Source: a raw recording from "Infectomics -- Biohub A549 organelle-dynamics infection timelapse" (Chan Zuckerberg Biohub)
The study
Live human lung adenocarcinoma cells (A549) carrying a fluorescent organelle reporter are imaged over time on Mantis, a combined label-free and light-sheet microscope, either uninfected or after adding Zika or dengue virus. The collection was made to follow organelles during infection; with this marker, 12 uninfected and 12 dengue fields are listed.

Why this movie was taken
It is one field of the dengue condition (MOI 5), not chosen for what it shows. Top panel: fluorescence, green = TOMM20 (mitochondria). The archive lists a magenta viral sensor, but this well shows only background there, so no channel reports which cells are infected. Bottom panel: label-free phase of the same field, one plane. 33 frames, 28.3 min apart, from 3.5 h to 18.58 h after infection (taking the archive's 'hours post perturbation' as the first frame); virus addition is not filmed. Scale 0.178 µm per pixel. Fluorescence is a projection that may not span the cells' whole depth, shown with gamma 0.7 and fixed contrast; the brightest parts can saturate. Bleaching, drift and focus are uncorrected. Other fields of this well may overlap.

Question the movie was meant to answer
Do the mitochondria and the cells' appearance change over these hours after dengue virus is added, and if so how and when?

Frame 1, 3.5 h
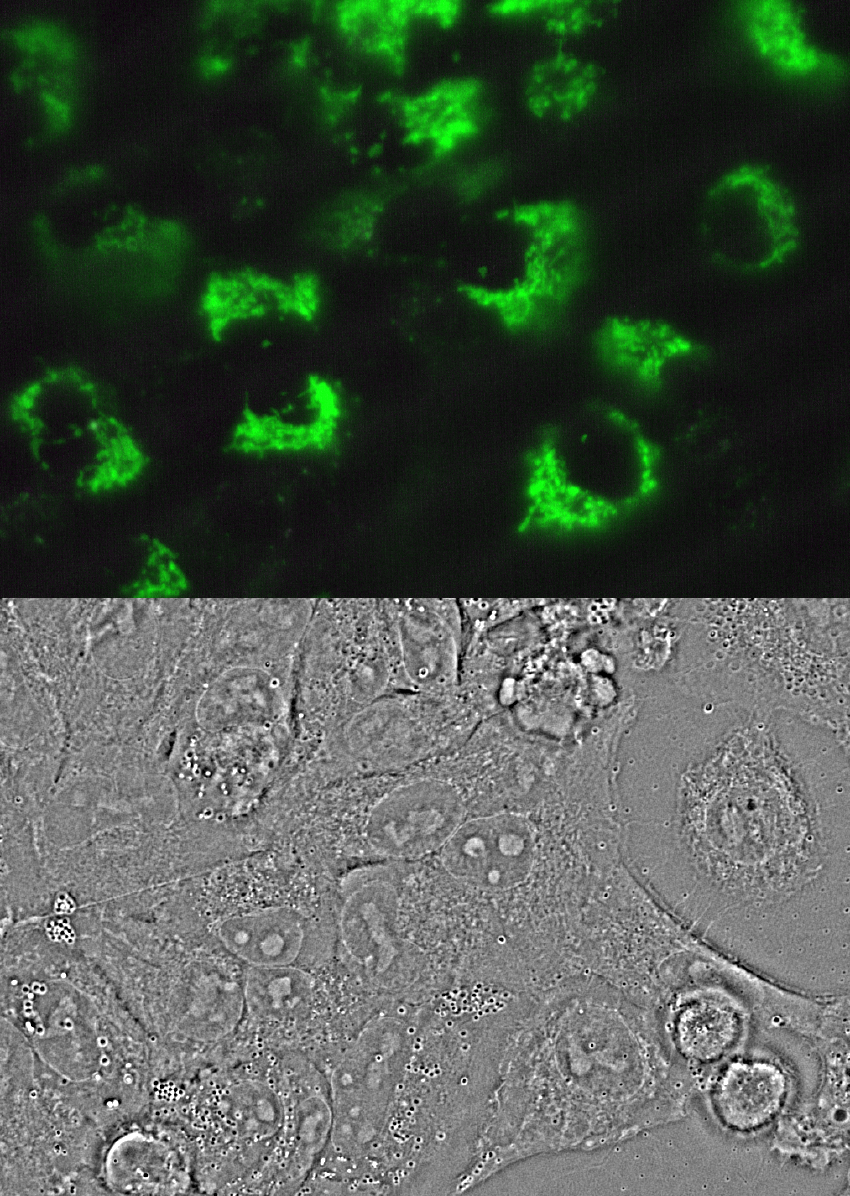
A549 cells, a lung epithelial line, form a nearly confluent sheet here, with a gap where one cell lies spread out almost alone. TOMM20 is a receptor of the outer mitochondrial membrane import complex, so its reporter outlines mitochondria but does not measure membrane potential or respiration. Mitochondria normally move on microtubules and keep fusing and dividing. In other work, dengue replicates on ER membranes beside the nucleus, and its proteins have been reported to alter mitochondrial fusion and fission, with elongation or fragmentation depending on the system. The movie asks whether such remodelling, or cell damage, appears here.

At 3.5 h, virus is probably still entering or beginning translation, and infection of any one cell cannot be confirmed. Most cells look intact: they are flat, with smooth nuclear outlines and distinct nucleoli. Their mitochondria pack into caps and crescents around nuclei as short rods and threads, too dense in places to resolve. Reporter level varies widely between neighbours, probably from uneven expression and from depth. Beaded clusters in several cells are probably lipid droplets or vesicles. One cell is already blebbing, with clumpy TOMM20 signal, and a few are rounded, either dividing or detaching; such early damage need not be viral. This is the baseline.

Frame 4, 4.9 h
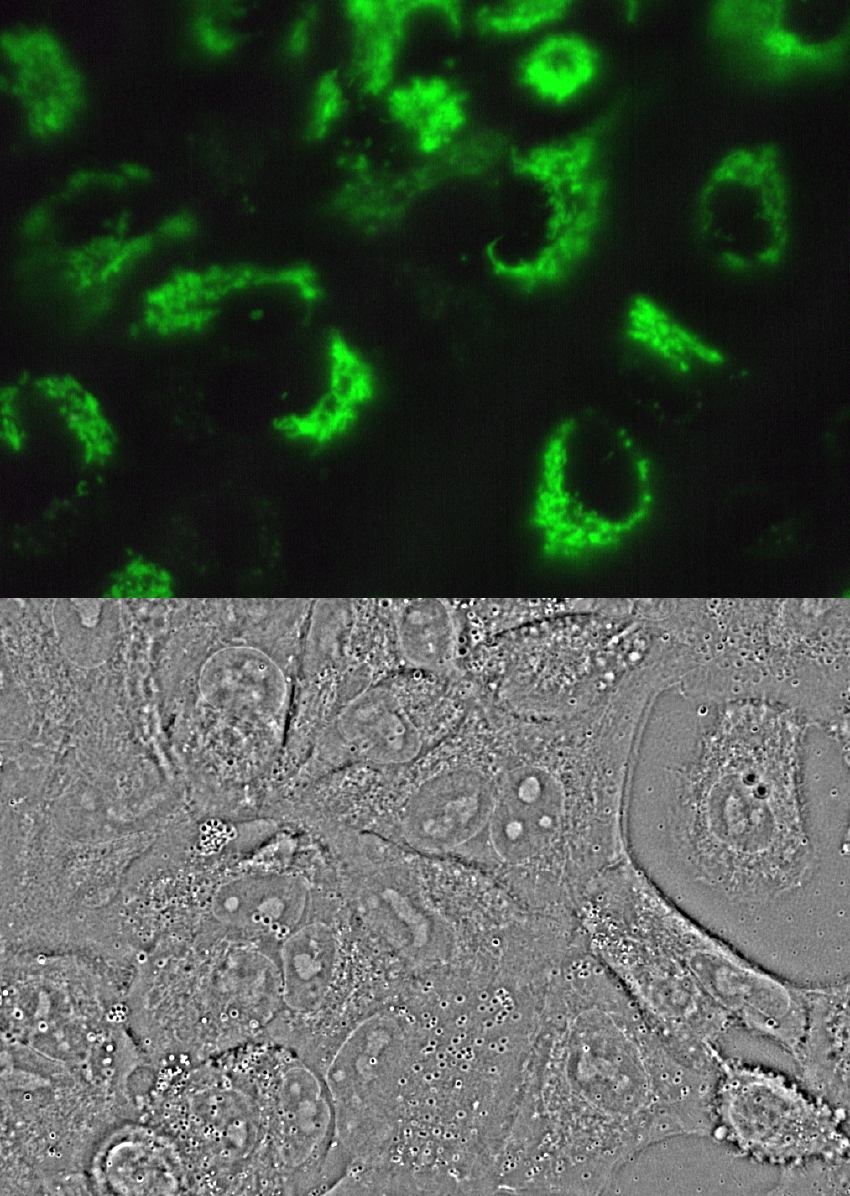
Several cells that looked damaged or detached are reattaching and spreading, so I correct the earlier reading: the blebbing cell was not dying. Its blebs retract by 4.0 h and it flattens into an elongated cell by 4.9 h, while its clumpy TOMM20 signal gathers into a bright ring, probably around the nucleus. The touching pair of round cells beside the gap also re-spreads: one is flat by 4.4 h, the other is still thick and ruffled at 4.9 h. They are probably daughters of a recent division, since blebbing and re-spreading normally follow mitosis, though no division was filmed. The round cell at the lower edge has not spread.

Mitochondria in the flat cells mostly shift as whole crescents around the nucleus, probably through microtubule transport and cell movement. No consistent fragmentation or elongation appears; the softer threads at 4.9 h may be focus. In one cell, clustered droplets or vesicles disperse gradually through the cytoplasm. None of this points specifically to dengue.

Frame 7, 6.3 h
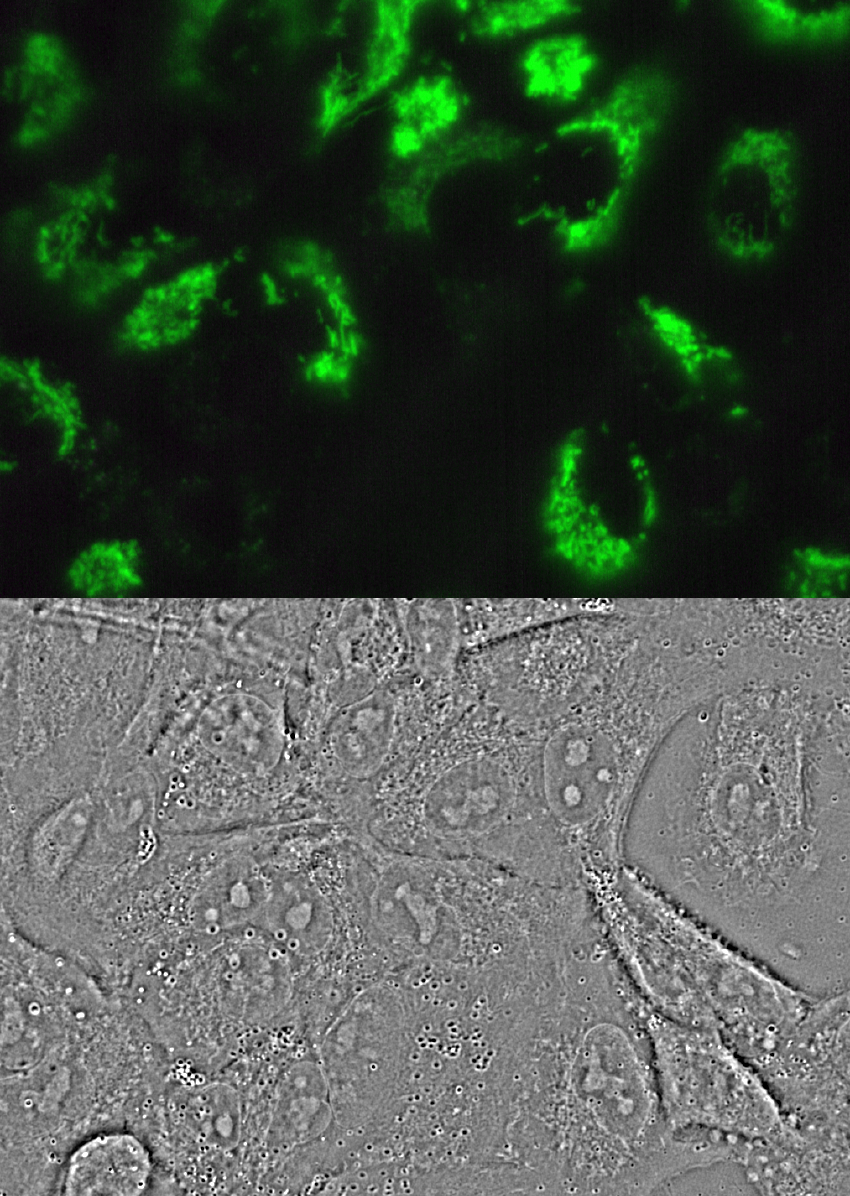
The post-mitotic-like recovery near the gap is finishing: the ruffled cell loses its blebs by 5.4 h and by 6.3 h is a flat, angular cell pressed against its neighbours, closing the small space between them. This fits cortical relaxation and renewed adhesion rather than injury. The lower-edge cell stays round with a compact TOMM20 clump, so it is either in a long mitotic delay or poorly attached.

Mitochondria travel with their nuclei. In the cell with three prominent nucleoli, the nucleus shifts toward the gap and the crescent follows, thinning while short rods spread along the other side of the nucleus. In the centre-left, two nuclei come side by side, and the TOMM20 caps end up flanking them; they may be neighbours or one binucleate cell. This is probably microtubule-linked organelle positioning during cell movement.

Threads look longer at 5.9 h and shorter at 6.3 h in some cells, but not consistently, so I see no sustained fission or fusion shift, and nothing attributable to dengue.

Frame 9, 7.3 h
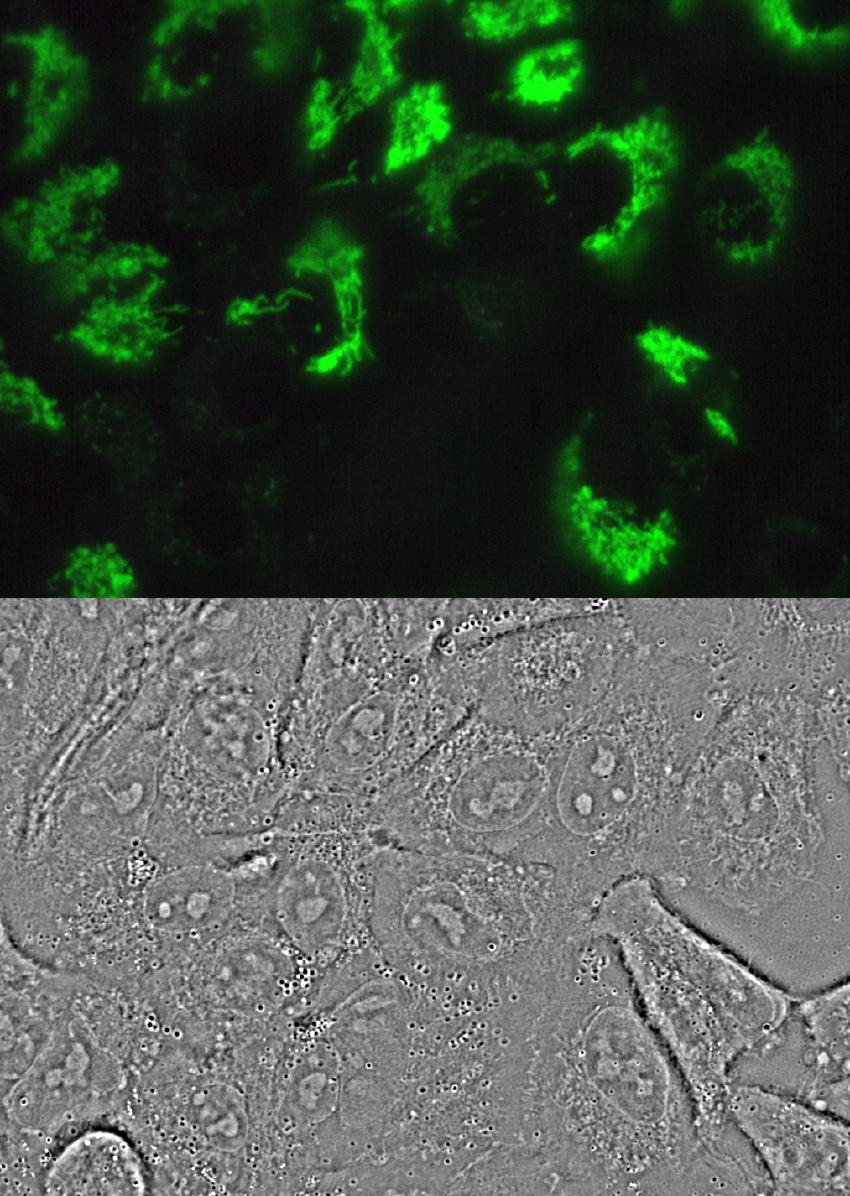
The A549 sheet is closing its gap from one side. The margin of the three-nucleoli cell's side advances between 6.3 and 6.8 h, and by 7.3 h it meets the formerly isolated spread cell, probably through lamellipodial crawling and new junctions. The two post-mitotic-like cells do the opposite: the lower one slides away, reopening space between them, so the closure at 6.3 h was temporary. Such motility argues against general early damage.

The paired centre-left nuclei separate from roughly 10 to 20 µm, favouring neighbouring cells over one binucleate cell. Long TOMM20 threads now lie between them, probably mitochondria drawn along microtubules.

Elsewhere mitochondria become more one-sided. Short rods leave the gap-distant side of the three-nucleoli nucleus, and in the lower-right flat cell the thin strand beside the nucleus withdraws as mitochondria collect at its lower pole. This is redistribution, with long threads in some cells and short rods in others, and no shared dengue-specific response. The lower-edge cell remains round.

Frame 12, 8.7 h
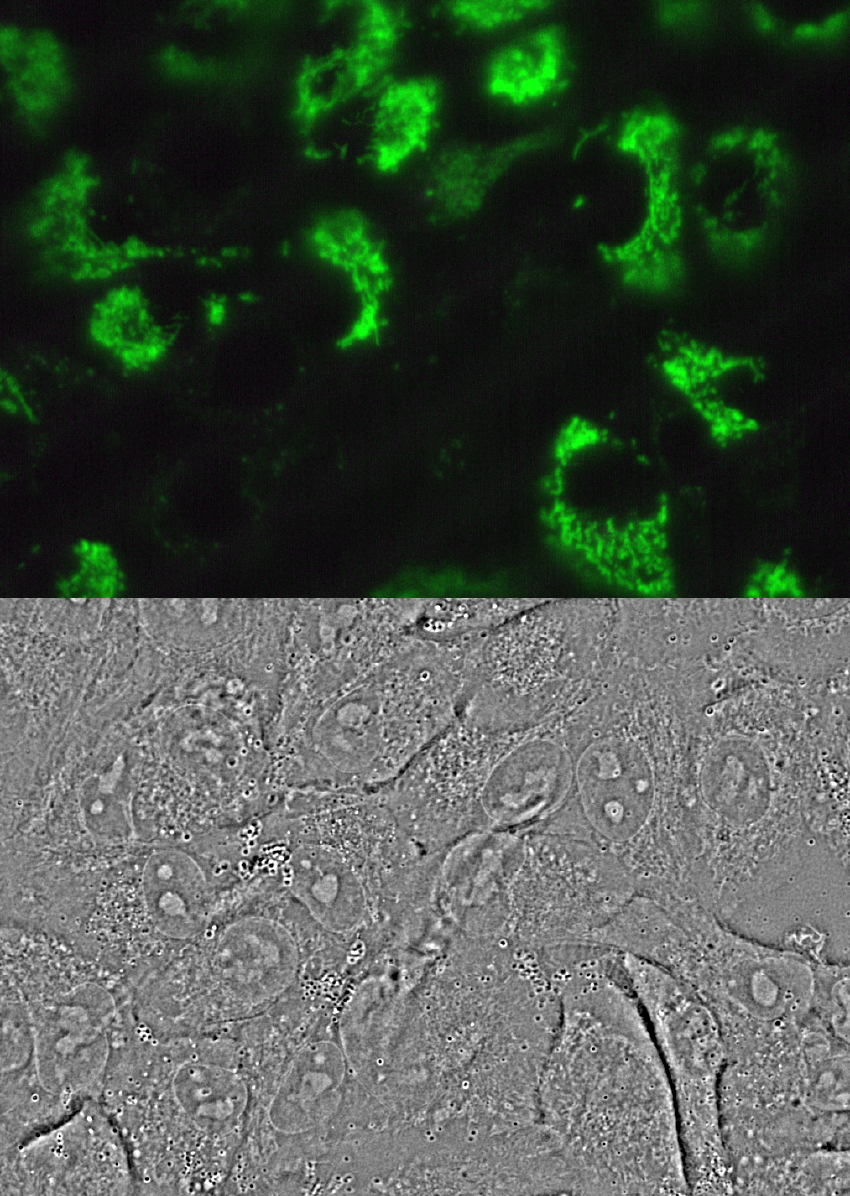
The A549 sheet keeps spreading and rearranging rather than showing progressive damage. The long-rounded lower-edge cell is now attaching: its smooth dome sinks by 8.2 h and draws out into a peaked edge by 8.7 h, so a failing cell is less likely. The two post-mitotic-like cells meet again. Their own reporter is too dim to follow, but the bright cell along the gap edge beside them, flat since 3.5 h and so not one of the pair, joins its separate TOMM20 patches into a forked network beside its nucleus.

In the lower-right flat cell, the mitochondrial withdrawal I noted at 7.3 h reverses. TOMM20 rods climb one side of the nucleus by 8.2 h and collect at the opposite pole by 8.7 h, probably by microtubule transport. This cell's margin becomes sharper as its nuclear outline fades, perhaps from thickening or nuclear displacement.

A ridge forms across the central nucleus by 8.7 h, probably a tension fold or an overlapping neighbour. The long threads between the paired nuclei shorten into separate clumps, suggesting retraction or local fission, but other crescents still contain short threads. I cannot link this to dengue.

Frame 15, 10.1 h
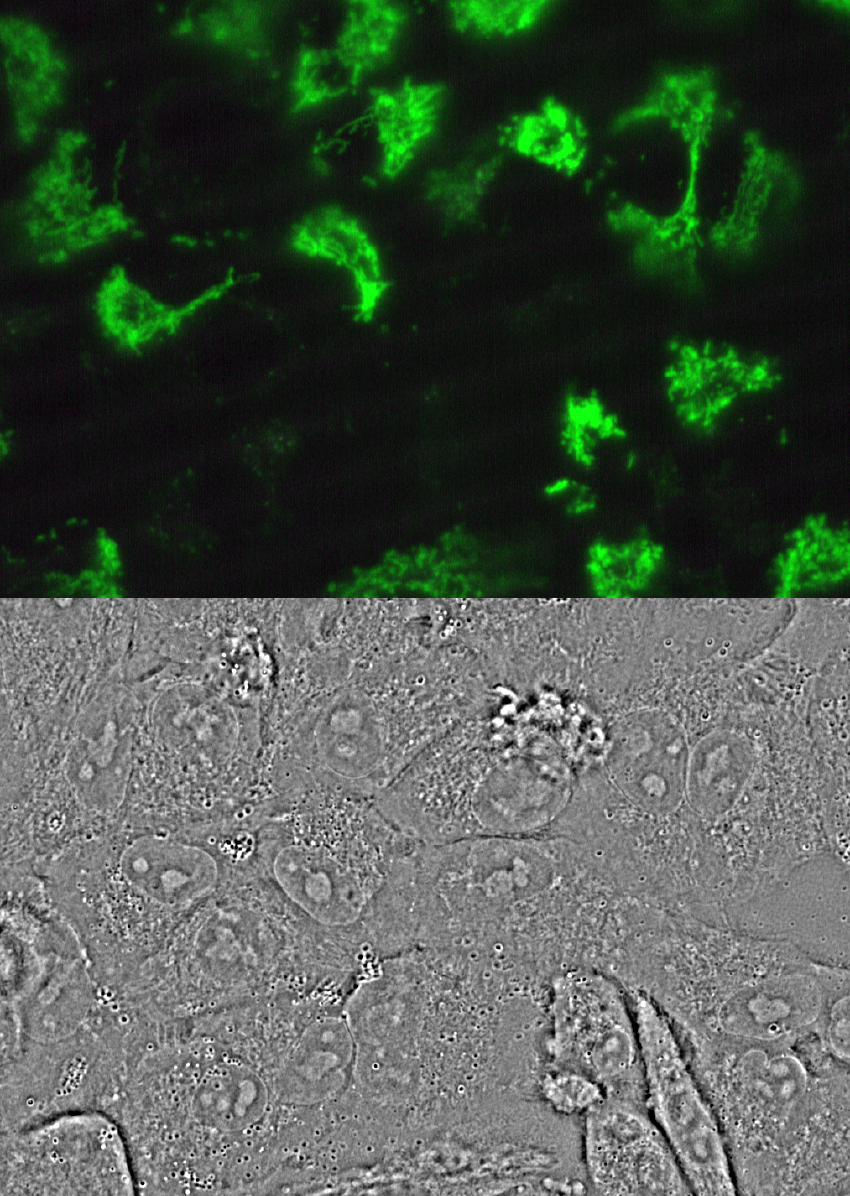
The flat lower-right A549 cell divides, the first division filmed here. By 9.2 h it is a sphere with no visible nuclear outline, and its mitochondria have become short rods spread through the periphery. By 9.6 h it is two blebbing cells, and by 10.1 h the daughters are mostly smooth, with a small TOMM20-containing lobe between them. Its sharpening margin and fading nucleus at 8.7 h were therefore probably mitotic entry. In other cells mitotic kinases drive mitochondrial fragmentation (PMC8595210), so these rods need not be viral.

The cell that blebbed at 3.5 h and re-spread by 4.9 h now relapses. It is flat through 9.6 h, then contracts and blebs by 10.1 h as its TOMM20 ring packs into a clump. If its first blebbing followed mitosis, another division this soon is unlikely, so injury or early death is more probable, cause unknown.

The three-nucleoli nucleus and its right-hand neighbour draw together, from about 22 to 13 µm. Their mitochondria are probably displaced: one crescent narrows to a strand between the nuclei, while the neighbour's ring gathers on its far side as threads.

The central ridge moves across several cells and leaves, favouring an overlapping motile cell over a tension fold.

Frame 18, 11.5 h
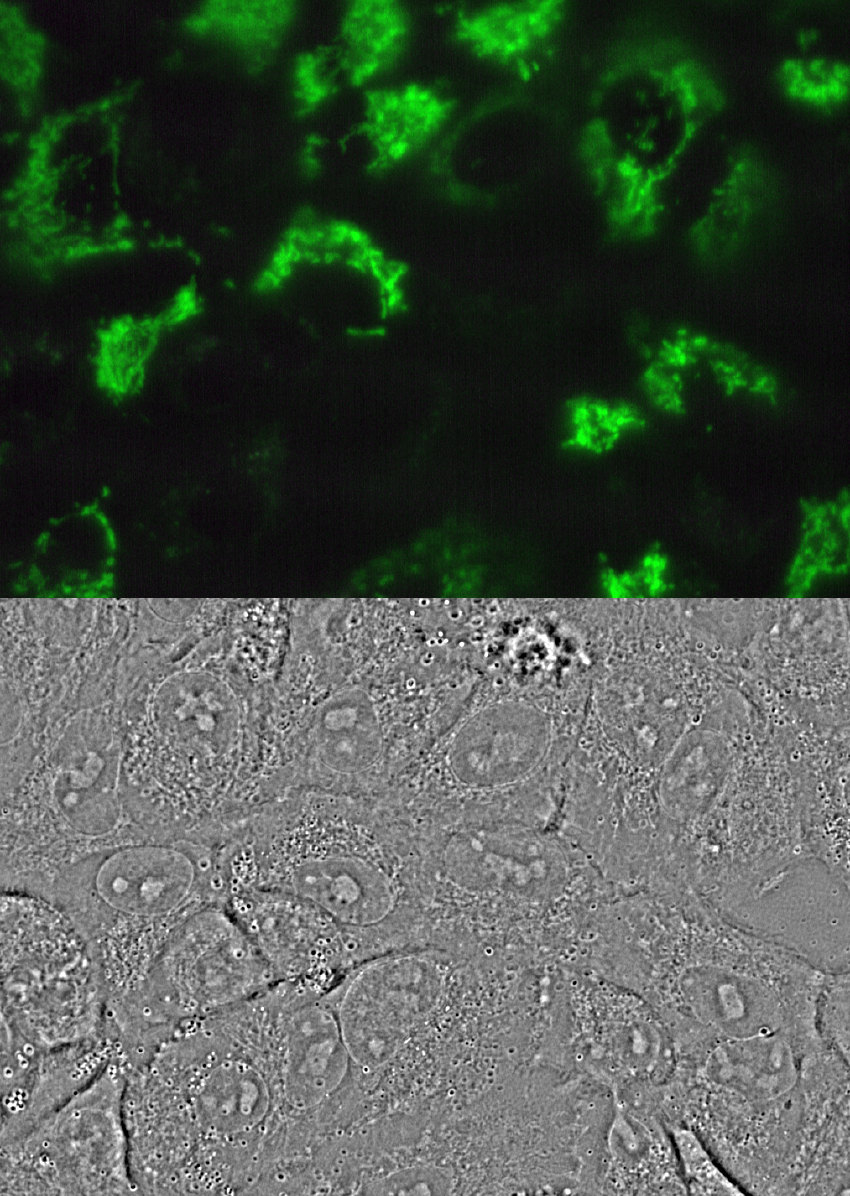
The A549 sheet keeps proliferating. A second filmed division occurs beside the paired centre-left nuclei: a cell loses its nuclear outline and sharpens its margin by 10.6 h, is a two-lobed, blebbing mass at 11.0 h, and is two flattening cells by 11.5 h. Its reporter is too dim to follow mitochondria. A left-edge cell also thickens without a visible nucleus, perhaps entering mitosis.

The earlier division looks incomplete. The upper daughter re-spreads, but a second, smaller nuclear profile lies beside her nucleus by 11.0 to 11.5 h, suggesting uneven chromosome segregation, and a thin bridge still joins her to the teardrop-shaped lower daughter. The lobe rounds and then disappears as its TOMM20 pieces join her cap, suggesting reabsorption.

The relapsed cell above the centre stays blebbed, shrinks, and slides off an intact nucleus that has its own faint TOMM20 ring. This outlasts post-mitotic blebbing seen here, so it may be dying or detaching, cause unknown.

Mitochondria spread partway around nuclei in the upper-left and lower-left cells, as threads and short rods. A process bridging two centre-left caps at 10.6 h withdraws by 11.0 h. There is still no shared dengue-like remodelling.

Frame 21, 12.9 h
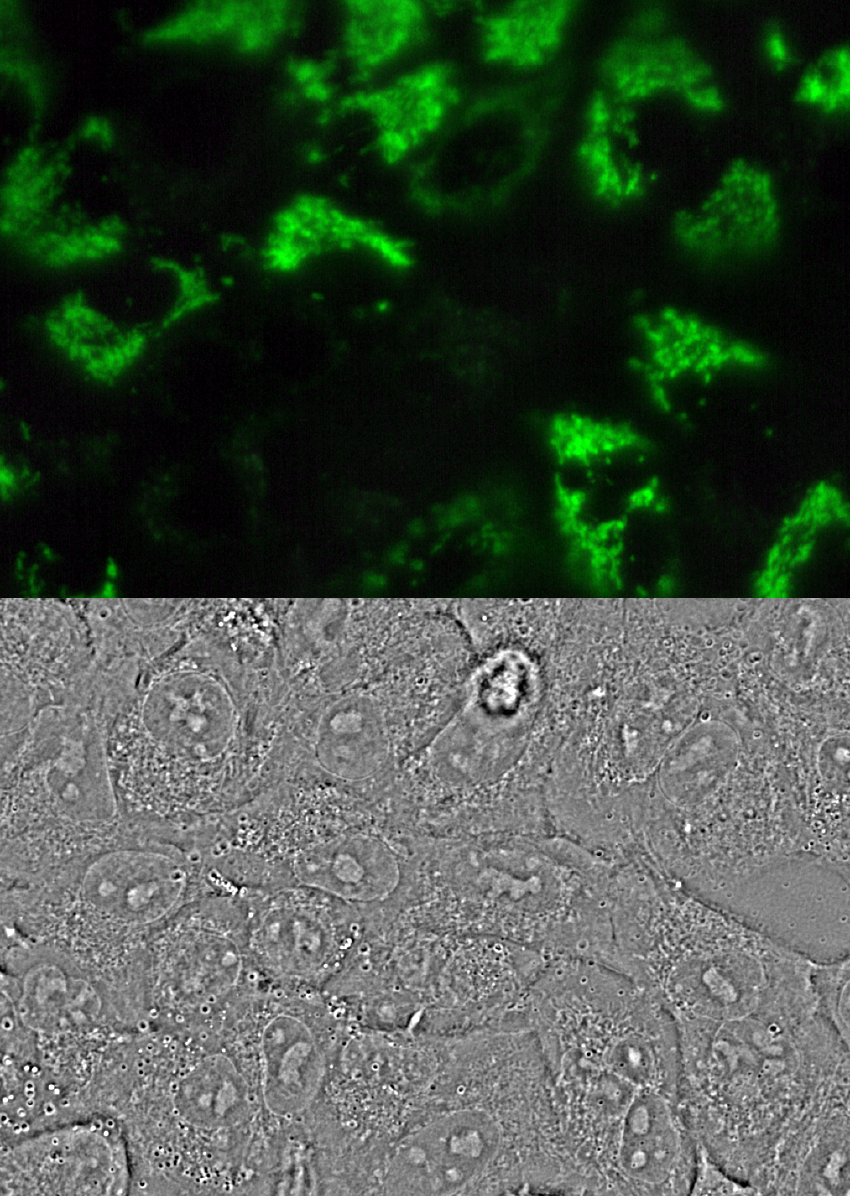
The A549 sheet is still dividing. A central cell whose nucleus was visible at 11.5 h loses it by 12.0 h, and at 12.5 h it shows two parallel chromosome plates, the clearest anaphase so far. By 12.9 h two flattening daughters lie there, but their reporter is too dim to show mitochondria. The centre-left division's daughters now have flat nuclei with nucleoli, and the left-edge cell has flattened with a lobed nucleus visible, consistent with mitotic exit.

The first filmed division, by contrast, seems to fail. Its daughters are still bridged at 12.0 h; the lower one's TOMM20 arms then extend up around her nucleus as they draw together, and by 12.9 h several nuclei lie in one almost continuous TOMM20 network with no clear border between them. Cytokinesis probably regressed, leaving a multinucleate cell, though two overlapping daughters cannot be excluded.

The blebbed cell above the centre shrinks from about 18 to 12 µm and slides back over the ringed nucleus, so death or detachment is more likely. It now holds little TOMM20; the bright mass it overlapped stays behind with a neighbour.

Mitochondria become more one-sided in the upper-left and upper-right cells. Threads look shorter and denser at 12.9 h, but softer focus contributes, so a dengue-linked shift remains unproven.

